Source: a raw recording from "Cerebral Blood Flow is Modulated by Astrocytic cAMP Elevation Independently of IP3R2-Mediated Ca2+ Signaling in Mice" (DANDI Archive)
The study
The authors ask whether raising cAMP in mouse cortical astrocytes changes blood vessel diameter, and whether this needs calcium release through IP3R2. Astrocytes express bPAC, an enzyme that makes cAMP under blue light, from an AAV.

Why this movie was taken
It is one of many recordings of bPAC mice, control mice and IP3R2 knockouts, not selected for its content and possibly uneventful. Female, 12 weeks, ketamine-xylazine anaesthesia. The file lists an Itpr2 mutant strain, but the caption does not call this animal a knockout, so its IP3R2 status is unsure. One-photon macroscope view of somatosensory cortex from above; albumin-mScarlet labels plasma, so surface vessels are bright. cAMP and calcium are not shown. Left: fluorescence. Right: smoothed change from the first 18 s, -5% (black) to +5% (white). Bright lines on both walls mean widening, dark lines narrowing, one of each movement. Blue light: 18.9 to 19.9 s; dimming of all vessels during it is light leak. The excerpt runs 0 to 119.2 s, 150 frames about 0.8 s apart, each averaging 4 raw frames. Sideways shifts were corrected and broad brightness changes divided out; slow, even vessel brightening can come from background bleaching. Scale not recorded.

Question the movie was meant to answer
Does the diameter of any surface vessel change after the blue-light pulse, and if so in which direction, where and when?

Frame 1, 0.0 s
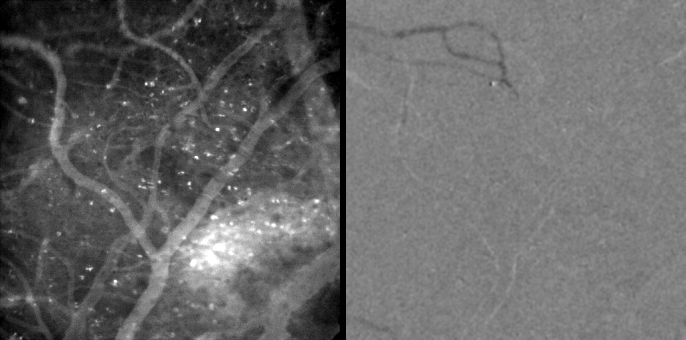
This is the surface of anaesthetised mouse somatosensory cortex, where albumin-mScarlet fills the plasma and outlines the pial vessels. The wide trunks merging into a Y are probably veins, which are compliant and have little muscle. Thinner, fainter branches probably include arterioles, whose smooth muscle sets local resistance and flow. Below the pia, astrocyte endfeet wrap the penetrating vessels and can release signals that alter that muscle's tone. The bright specks scattered between vessels may be perivascular or meningeal macrophages that have taken up albumin.

The coming blue pulse should make bPAC raise cAMP in astrocytes. The experiment asks whether this changes vessel calibre and whether that requires IP3R2 calcium release; this animal's IP3R2 status is unsure, and neither messenger is visible.

Before any pulse, vascular tone is already not constant. A thin, looping, branched network, probably arteriolar, is dark along its length in the change map, so it contains less plasma signal than its own 18 s average and is probably narrower. The whole connected network shares this state, which fits spontaneous vasomotion. The large trunks show only faint edges and are near baseline. Any later response must therefore exceed these unstimulated swings.

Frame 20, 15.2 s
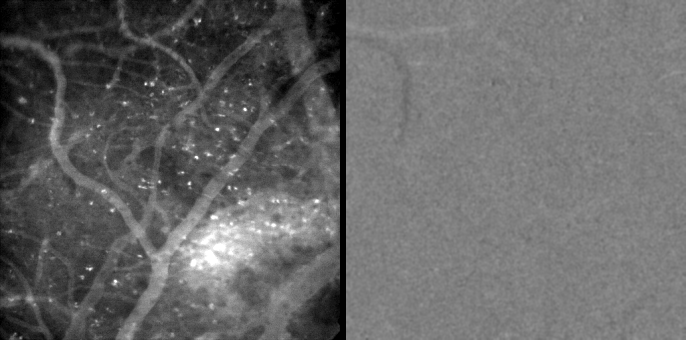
Still before the blue pulse, individual vessels are changing their plasma signal one by one, so the cause is local and not a shared brightness drift. The thin looping network is still dark at 3.2 s and returns to baseline by 4.8 s. Plasma signal then fills its stem by about 8 s, the whole loop by 9.6 s, and lingers only in the far branches at 11.2 s, so the change passes from stem to branches. The upper stretch of the left trunk brightens at 4 to 8 s, then is dark at 12.8 and 15.2 s, while the lower-left vessel goes from dark to bright between 4.8 and 10.4 s.

In the trunk the change fills a band inside the lumen, without paired wall lines, and fades out further along. That fits a passing change in the ratio of red cells to plasma better than a change in calibre, because red cells exclude the dye and absorb light. My earlier reading of narrowing in the thin network is therefore uncertain; varying red cell flux could explain it too, perhaps driven by upstream vasomotion. The vessels of the Y vary by only about 1 to 2% in width, with no sustained change.

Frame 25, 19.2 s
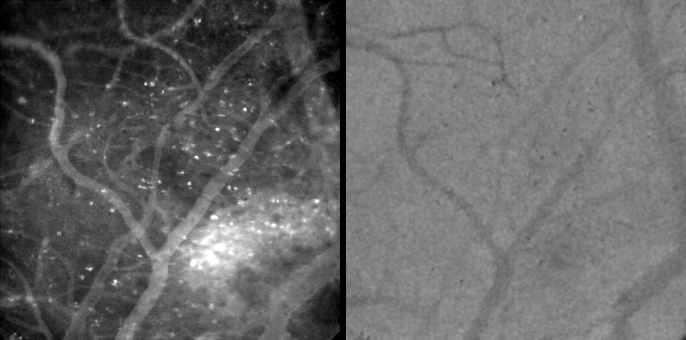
The thin branched network now looks as if packets of blood with differing plasma content are passing along it. At 15.2 to 16 s plasma signal rises first in the stem, and at 16.8 s it is strongest in the distal branches. By 17.6 s the stem is dark while the far branches are still bright, and by 18.4 s the dark phase has spread through much of the network. This stem-to-branch order fits changing red cell content, and suggests a feeding arteriole dividing into branches. A travelling change in wall tone remains possible, and 0.8 s sampling could mislead about direction. It further weakens my first reading of simple narrowing.

This dark phase began before the blue light, so bPAC cannot have caused it. At 19.2 s the pulse is on and every vessel darkens across its full width at once, as light leak would; it is not constriction. Astrocytic cAMP should now be rising if bPAC is active, but no calibre response can be judged yet.

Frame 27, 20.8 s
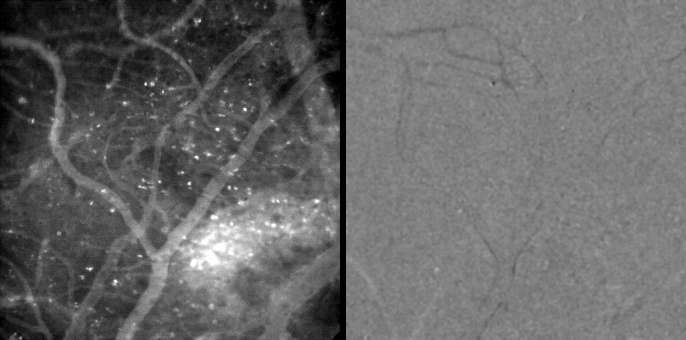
The probable veins of the Y narrow slightly just after the pulse. Faint dark lines lie along both walls of the stem and both arms, visible at 20.0 s and sharper at 20.8 s, while the lumen between them is near baseline. The three vessels lose about 2 to 3% of their width together, roughly twice their slow pre-pulse variation, so this is a matched calibre change and not movement of one wall. Falling venous filling pressure is a likelier cause than active wall contraction, because the change is shared and fast; one episode cannot tie it to cAMP.

The light leak has ended and the broad darkening has lifted from the vessels, which confirms that it was not constriction. Astrocytic cAMP is probably still elevated, because bPAC activity and cAMP breakdown usually outlast a short pulse by seconds or more.

The thin network remains dark, now including its far branches, continuing a phase that began before the pulse. The lower-left vessel is slightly bright, so vessels still behave individually.

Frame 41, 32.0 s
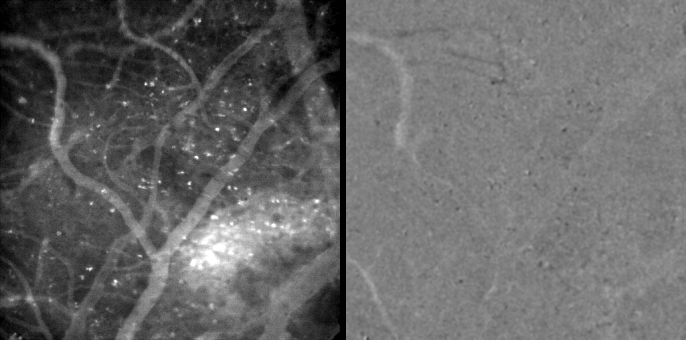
The veins of the Y have switched from slight narrowing to slight widening. Their wall lines turn from dark to bright as the narrowing lifts between 22.4 and 24.0 s, and from 24.8 s the stem and both arms are together about 2 to 3.5% wider than baseline, easing at 28.0 s and rising again by 29.6 to 31.2 s. Both walls move outward, so this is a calibre change; passive filling by more inflow or higher venous pressure is likelier than active venous relaxation. It follows the pulse by about 5 s, but whether cAMP caused it cannot be told from one trial.

The upper left trunk instead fills with plasma signal across its lumen, building between 28.0 and 32.0 s, and the band stops abruptly where a side branch joins. That fits plasma-rich blood in one segment. The thin bright line beyond the junction behaves differently: it comes and goes with the widening of the Y, so it is probably the wall of the widened left arm.

The thin network stays darker than baseline, unevenly. Because this phase began before the light, bPAC may at most have prolonged it; narrowing and altered red cell flux both remain possible.

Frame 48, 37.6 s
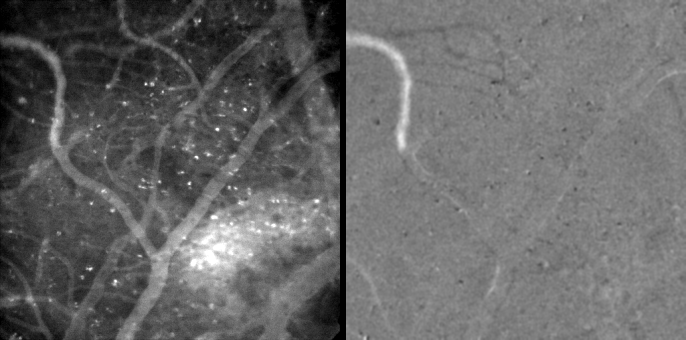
The upper left trunk is now carrying or holding blood that is much richer in plasma than at baseline. Albumin-mScarlet signal climbs across its lumen after a brief dip at 34.4 s and is strongest at 36.8 to 37.6 s. The rise fills the vessel without paired wall lines, so dilation is not the simplest explanation. It still stops at the side-branch junction. Perhaps this segment drains slowly and its red cells separate from plasma, while faster inflow dominates beyond it.

The veins of the Y widen again at the same time. After returning to baseline at 32.8 s, the stem and both arms widen together to about 4 to 5% above baseline at 36.0 s and ease by 37.6 s; the lines along the right arm, the left arm and the stem are the walls of these wider vessels. The side branch brightens faintly in step, as a small vein filling with them would. A shared rise in venous filling explains all of this more simply than separate streams.

The thin network stays dark, while the neighbouring top vessel is slightly bright at 35.2 to 36.0 s. About 17 s after the pulse the veins have been mostly wider than baseline since about 24 s, but by a small and fluctuating amount.

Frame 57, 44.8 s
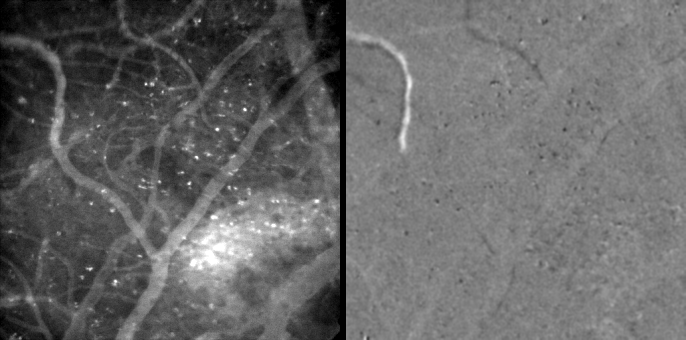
The veins of the Y end their mostly widened spell. They are still about 3% wide at 41.6 s, then pass through baseline at 43.2 s and are about 2% narrower by 44.8 s. The fine bright lines at the side branch, right arm and stem fade with this, because they mark the walls of the widened veins. A vessel near the top darkens along its length from 42.4 s as the veins narrow, so it may be a small vein losing blood with them.

The upper left trunk is losing plasma-rich blood. Albumin signal fades from about 39 to 43.2 s, then by 44.8 s becomes a narrower band toward the outer side of the bend, with a dark band in the inner part of the lumen. The tissue beside the trunk does not shift by a matching amount, so red-cell-rich blood on the inner side explains this better than sideways movement.

The thin network leaves its dark phase by about 41.6 s and is slightly richer in plasma than baseline at 42.4 to 44.8 s. About 25 s after the pulse, the small venous widening has not lasted.

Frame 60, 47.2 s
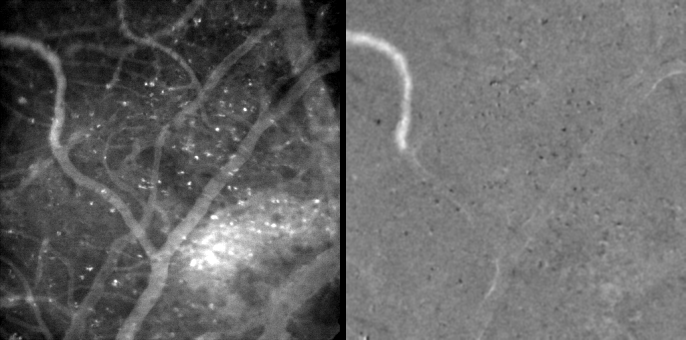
The veins of the Y widen again, from slightly below baseline at 45.6 s to about 2% above it by 47.2 s, and the fine lines below the side branch, in the right arm and at the stem reappear with this. Peaks of width have now come at about 26, 30, 36, 42 and 47 s, 4 to 6 s apart, in all three vessels at once. That favours one shared rhythm of venous filling, from venous pressure, breathing undersampled at 0.8 s, or slow vasomotion upstream; slow astrocyte signalling is a less likely driver of each cycle.

The upper left trunk stays rich in plasma, and albumin signal spreads back across its lumen. The band is still narrow, with a dark inner side, at 45.6 s. It broadens from 46.4 s, most clearly just before the side branch, and the inner dark band is gone by 47.2 s. Plasma-rich blood has probably reclaimed the inner side, because the tissue beside the trunk does not move with it.

The dark vessel near the top returns close to baseline by 46.4 s as the veins widen. About 27 s after the pulse, the veins fluctuate around a width close to baseline and hold no lasting change.

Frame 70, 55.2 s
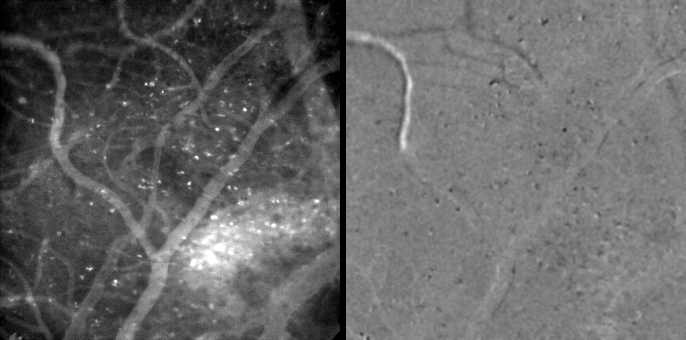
The thin branched network is repeating its pre-pulse behaviour. Plasma signal rises in the stem beside the upper left trunk at 49.6 s and in the distal branches by 51.2 s. The stem is dark by 52.8 s, and darkness reaches the far branches by 53.6 s. This again suggests a passing change in red cell content, perhaps driven by vasomotion upstream, although a wave of narrowing remains possible. Its recurrence argues against a new bPAC effect.

The veins of the Y continue their shared cycle: they are near baseline at 48.8 to 49.6 s, about 3% wider at 52.0 s and at baseline again by 53.6 s. The neighbouring top vessel follows them, dark by 48.8 s, recovered by 51.2 to 52.0 s and dark again by 55.2 s, so it behaves like part of the venous system and not like the thin network.

The upper left trunk loses much of its extra plasma signal at 51.2 s and regains it by 52.8 s. By 55.2 s it is again a narrow band with a dark inner side, as at 44.8 s. About 35 s after the pulse, no lasting calibre response is established.

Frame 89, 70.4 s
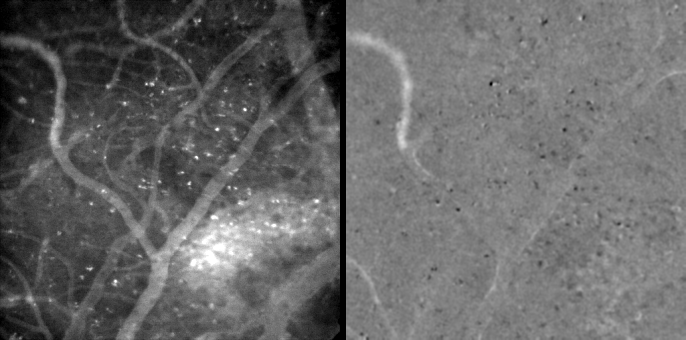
The thin branched network passes through another long phase of low plasma signal and recovers. It is dark along most of its length from 55.2 to 65.6 s, fades by 68.0 s and is near baseline by 70.4 s. A single packet of blood would probably wash through sooner, so I correct my emphasis on passing content: a sustained rise in red cell fraction or narrowing fits better. Walls this fine are not resolved. A similar phase began before the light, so bPAC is not needed.

The veins of the Y swing more widely. They are 2 to 3% wide from 57 to 62 s, about 1 to 2% narrow at 64.8 s and nearly 5% wide at 68.0 s, together in the stem and both arms. The gaps between peaks lengthen to about 6 and then 10 s, so the rhythm is not fixed like breathing; slow changes in inflow or venous pressure fit better. These swings equal the early widening after the pulse.

The upper left trunk keeps redistributing plasma-rich blood. Its inner side is dark for much of 55 to 67 s, and refills from the side-branch end at 67.2 s up the trunk by 68.8 s; by 70.4 s the signal is broad, even and weaker. The tissue beside it does not move to match, so shifting streams are likely. About 50 s after the pulse, no lasting calibre response is established.

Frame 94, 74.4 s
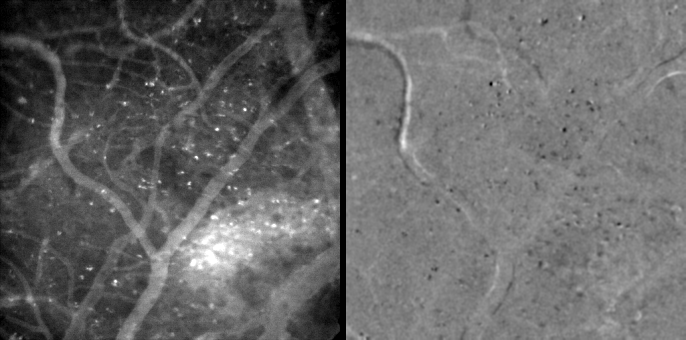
The thin branched network is refilling with plasma-rich blood from its stem outward. Albumin signal appears in the stem at 72.0 s, reaches its bend by 72.8 s and the further branches by 73.6 s, and is still in the stem and far branches at 74.4 s. This stem-to-branch order repeats the pre-pulse pattern and favours moving blood content, though a spreading relaxation of the vessel wall remains possible.

The veins of the Y narrow meanwhile, from about 2% above baseline at 70.4 s to 2.4% below it at 72.8 to 73.6 s. The neighbouring top vessel darkens with them, most at 72.8 s, so it follows the veins and changes opposite to the network; this weakens my suggestion, made when both were dark, that they share an upstream supply. On the Y stem the right wall is dark and the left wall faintly bright because a small leftward displacement adds to the narrowing.

The upper left trunk's plasma-rich blood narrows toward the outer side, with a dark inner side by 74.4 s, as at 44.8 and 55.2 s. Shifting streams within its lumen remain the best reading. About 55 s after the pulse, the veins fluctuate without a sustained change.

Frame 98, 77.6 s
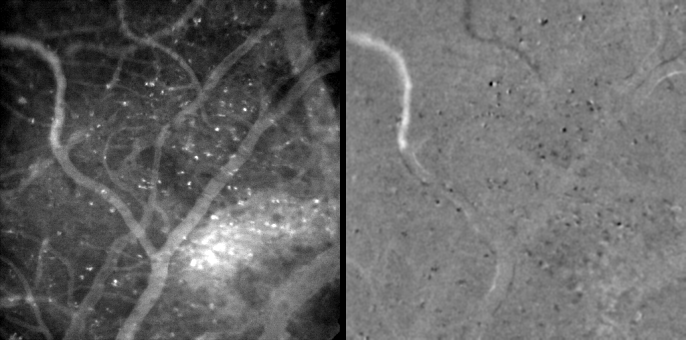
The veins of the Y refill abruptly. The stem and both arms go from about 2% narrower than baseline at 73.6 s to nearly 4% wider at 76.0 s, then ease by 77.6 s, and the neighbouring top vessel lightens and darkens again with them. A swing this fast and shared suits passive filling from a pressure change better than slow wall relaxation.

The thin branched network has finished passing its plasma-rich blood. The albumin signal leaves the stem by 75.2 s while the far branches are still bright, then fades there by 76.0 to 76.8 s. Both the arrival and the loss therefore ran from stem to branches, which strengthens the reading of blood of different red cell content washing through over about 4 s; a brief wave of relaxation is less likely but not excluded.

In the upper left trunk, plasma-rich blood stays against the outer side until about 75 s. The inner side brightens first at the side-branch end, by 76.0 s, and the rest follows by 76.8 s, during the venous refilling. This suits rearranging streams, perhaps pushed by pressure at the junction. The signal still ends at the side branch. About 58 s after the pulse, no lasting calibre change is established.

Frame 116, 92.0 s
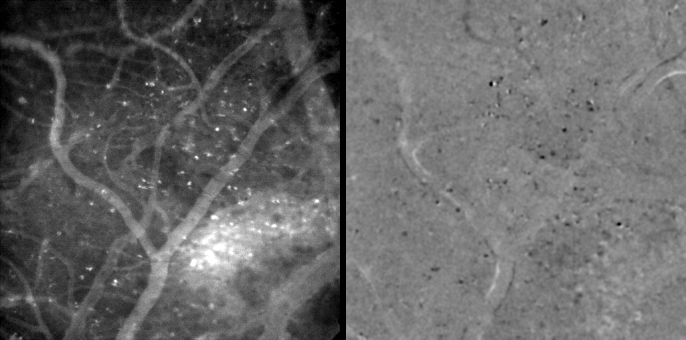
The veins of the Y narrow more than at any earlier time. The stem and both arms fall together to about 4 to 5% below baseline at 82.4 to 83.2 s, recover to slightly above it by 87.2 s, dip about 2% at 89.6 to 90.4 s and recover again at 92.0 s. The neighbouring top vessel is darkest at the same minimum. A shared fall in venous filling fits, and it comes more than 60 s after the pulse, so large swings here need no blue light close before them.

The upper left trunk loses nearly all of its extra plasma signal. Albumin signal is strong at 82.4 to 83.2 s, falls by 84.8 s, recovers as a tight band at 89.6 s and is almost at baseline by 92.0 s. The trunk is brightest while the other veins are narrowest, so its signal does not follow their calibre; blood with more red cells has probably replaced the plasma-rich blood.

The inner-side line beyond the side branch is faint at 82.4 and 89.6 s, when the Y is narrow, and clear at 92.0 s, when it has widened. It is therefore better read as the moving wall of the left arm than as a stream that replaces the trunk's. About 73 s after the pulse, no sustained calibre response is established.

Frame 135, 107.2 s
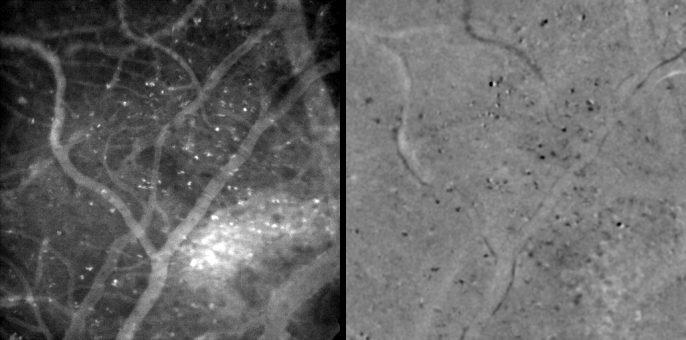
The upper left trunk is alternating between plasma-rich and near-baseline blood, so I correct my note at 92.0 s: the plasma-rich blood was not lastingly replaced. Albumin signal returns by 93.6 to 94.4 s, fades by 96.8 s, rises again at 99.2 to 100 s and falls by 102.4 s; it stays weak through 107.2 s, and each return is smaller than before 92 s. Irregular inflow into this slow segment could do this.

The line beyond the side branch is clear at 96.8 s and faint at 94.4 s. It follows the width of the Y, which is about 1% above baseline at 96.8 s and 2% below it at 94.4 s, so it does not show a second stream competing with the trunk's.

The veins of the Y then narrow strongly again, to about 4% below baseline at 105.6 to 106.4 s, in the stem and both arms. The dark lines look strongest on one wall because slow sideways displacement of the vessels adds to the narrowing. The top vessel darkens with them, while the stem of the thin network turns from dark at 102.4 s to bright at 107.2 s, perhaps the start of another plasma-rich phase. About 87 s after the pulse, no sustained calibre response is established.

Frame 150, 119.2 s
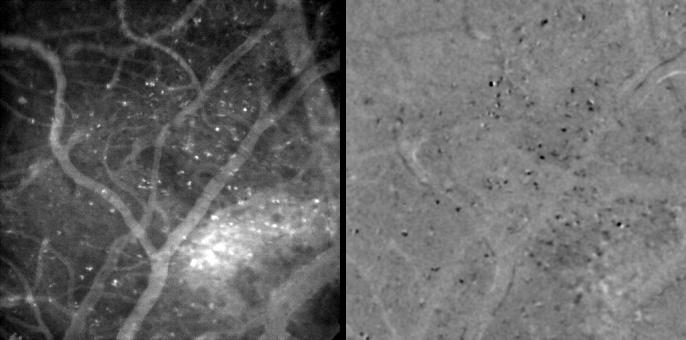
The veins of the Y refill once more. The stem and both arms go from about 3% below baseline at 107.2 s to about 2% above it at 108.8 to 110.4 s, narrow by about 2% at 115.2 s and are near baseline from 116 s. The flips of the stem's right wall from dark to bright are part of this shared cycle, seen more clearly on one wall because the vessels have also slipped sideways. This fits fluctuating venous filling, and is too fast for slow active wall tone. The right arm's far end keeps a bright line beside dark ones, which is gradual displacement of that stretch.

The side branch and the line beyond it brighten as the veins widen and are no brighter than in earlier wide phases, so they do not show a new plasma-rich inflow. The trunk above peaks weakly at 108.8 to 109.6 s and fades to baseline by 119.2 s. The thin network brightens into its branches at 108.8 s and is near baseline by 112 s, another brief passage of plasma-rich blood.

About 99 s after the pulse, the veins hold no sustained change. Small arteriolar changes could be missed, and with unsure IP3R2 status this cannot show whether that receptor is needed.

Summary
Pial vessels carry blood over the cortex; arterioles set local flow through smooth-muscle tone, and astrocyte endfeet can influence that tone. Albumin-mScarlet reports plasma, so its signal depends on both vessel calibre and red cell content.

Before the pulse, vessels already changed individually. A thin, probably arteriolar network was dark at 0 s, and bright-then-dark sequences passed from its stem to its branches. The pulse at 18.9 to 19.9 s dimmed all vessels through light leak. The network's existing dark phase lasted until about 41.6 s; another ran from about 53 to 69 s, and stem-to-branch brightening followed at 72 to 76 and 106 to 111 s.

The stem and both arms of the Y, probably veins, changed width together: about 3% narrower at 20.0 to 21.6 s, on average 2% wider from 24 to 42 s, then swinging between about 5% narrower and 5% wider until the end. The neighbouring top vessel dimmed whenever they narrowed.

From about 28 s the upper left trunk, probably a vein, filled with extra plasma signal, which fluctuated strongly, weakened after 92 s and was gone by 119.2 s. It stopped at a side branch, which suggests changed blood content in one segment.

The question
Yes, but only slightly and not lastingly. After the pulse the veins of the Y narrow by about 3% at 20.0 to 21.6 s, then widen by about 2% on average from 24 to 42 s, peaking near 5% at 36.0 s. Both walls move and all three vessels agree, while the bright specks stay sharp, so neither one-sided movement nor focus explains it well. Before the pulse the same vessels varied by only about 1% when smoothed.

Whether the light caused this is unsure. Later swings are as large (wide at 68.0 s, narrow at 82.4 and 106.4 s) with no pulse near them. In another field of this mouse two probable veins also widened by about 5% at 30 to 40 s, and one other bPAC mouse widened for longer, but a third did not; in one control, given a shorter pulse, the large vessel stayed within about 1.5%. Shared passive filling is likelier than active venous tone. One probable arteriole at the upper right may have widened by 1 to 2% around 40 to 50 s, unevenly along its length, which is not established. The thin network's walls are unresolved, and its swings began before the light. The trunk's strong signal fills the lumen without matching wall lines, so it is not clear dilation. One trial in one animal of unsure IP3R2 status cannot test the receptor.

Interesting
1. The veins of the Y widen and narrow together every 4 to 10 s, with larger swings after the pulse than before. The top vessel's brightness, the side branch and the line beyond it follow the same cycle. I am confident that the change is shared, but not of its cause: venous pressure, upstream vasomotion or an undersampled breathing rhythm could drive it. Faster imaging with breathing and blood pressure recorded, and many trials with and without light, would separate these.

2. The thin network repeatedly changes from stem to branches, its far end lagging the stem by about 1.3 s, before and after the pulse. This could be changing red cell content driven by upstream vasomotion, or a wave of wall tone. I am confident of the order, less of the cause. Two-photon imaging of diameter and red cell flux would separate them.

3. The upper left trunk's plasma-rich blood ends at the side branch and sometimes occupies only the outer half of the lumen (44.8, 55 to 67, 74.4 s), although the tissue beside it does not shift to match. At 67 to 69 and 75 to 77 s the inner half refilled from the junction end upward. Unmixed streams in a slowly draining segment are a reasonable guess; labelled red cells and line scans would show flow direction and content.

4. The bright specks, possibly albumin-laden macrophages, increasingly show dark and bright spots by 77.6 and 119.2 s. Small tissue displacement and gradual fading are more likely than cell movement; my confidence that the cells move is low. A macrophage reporter with z-stacks would test this.

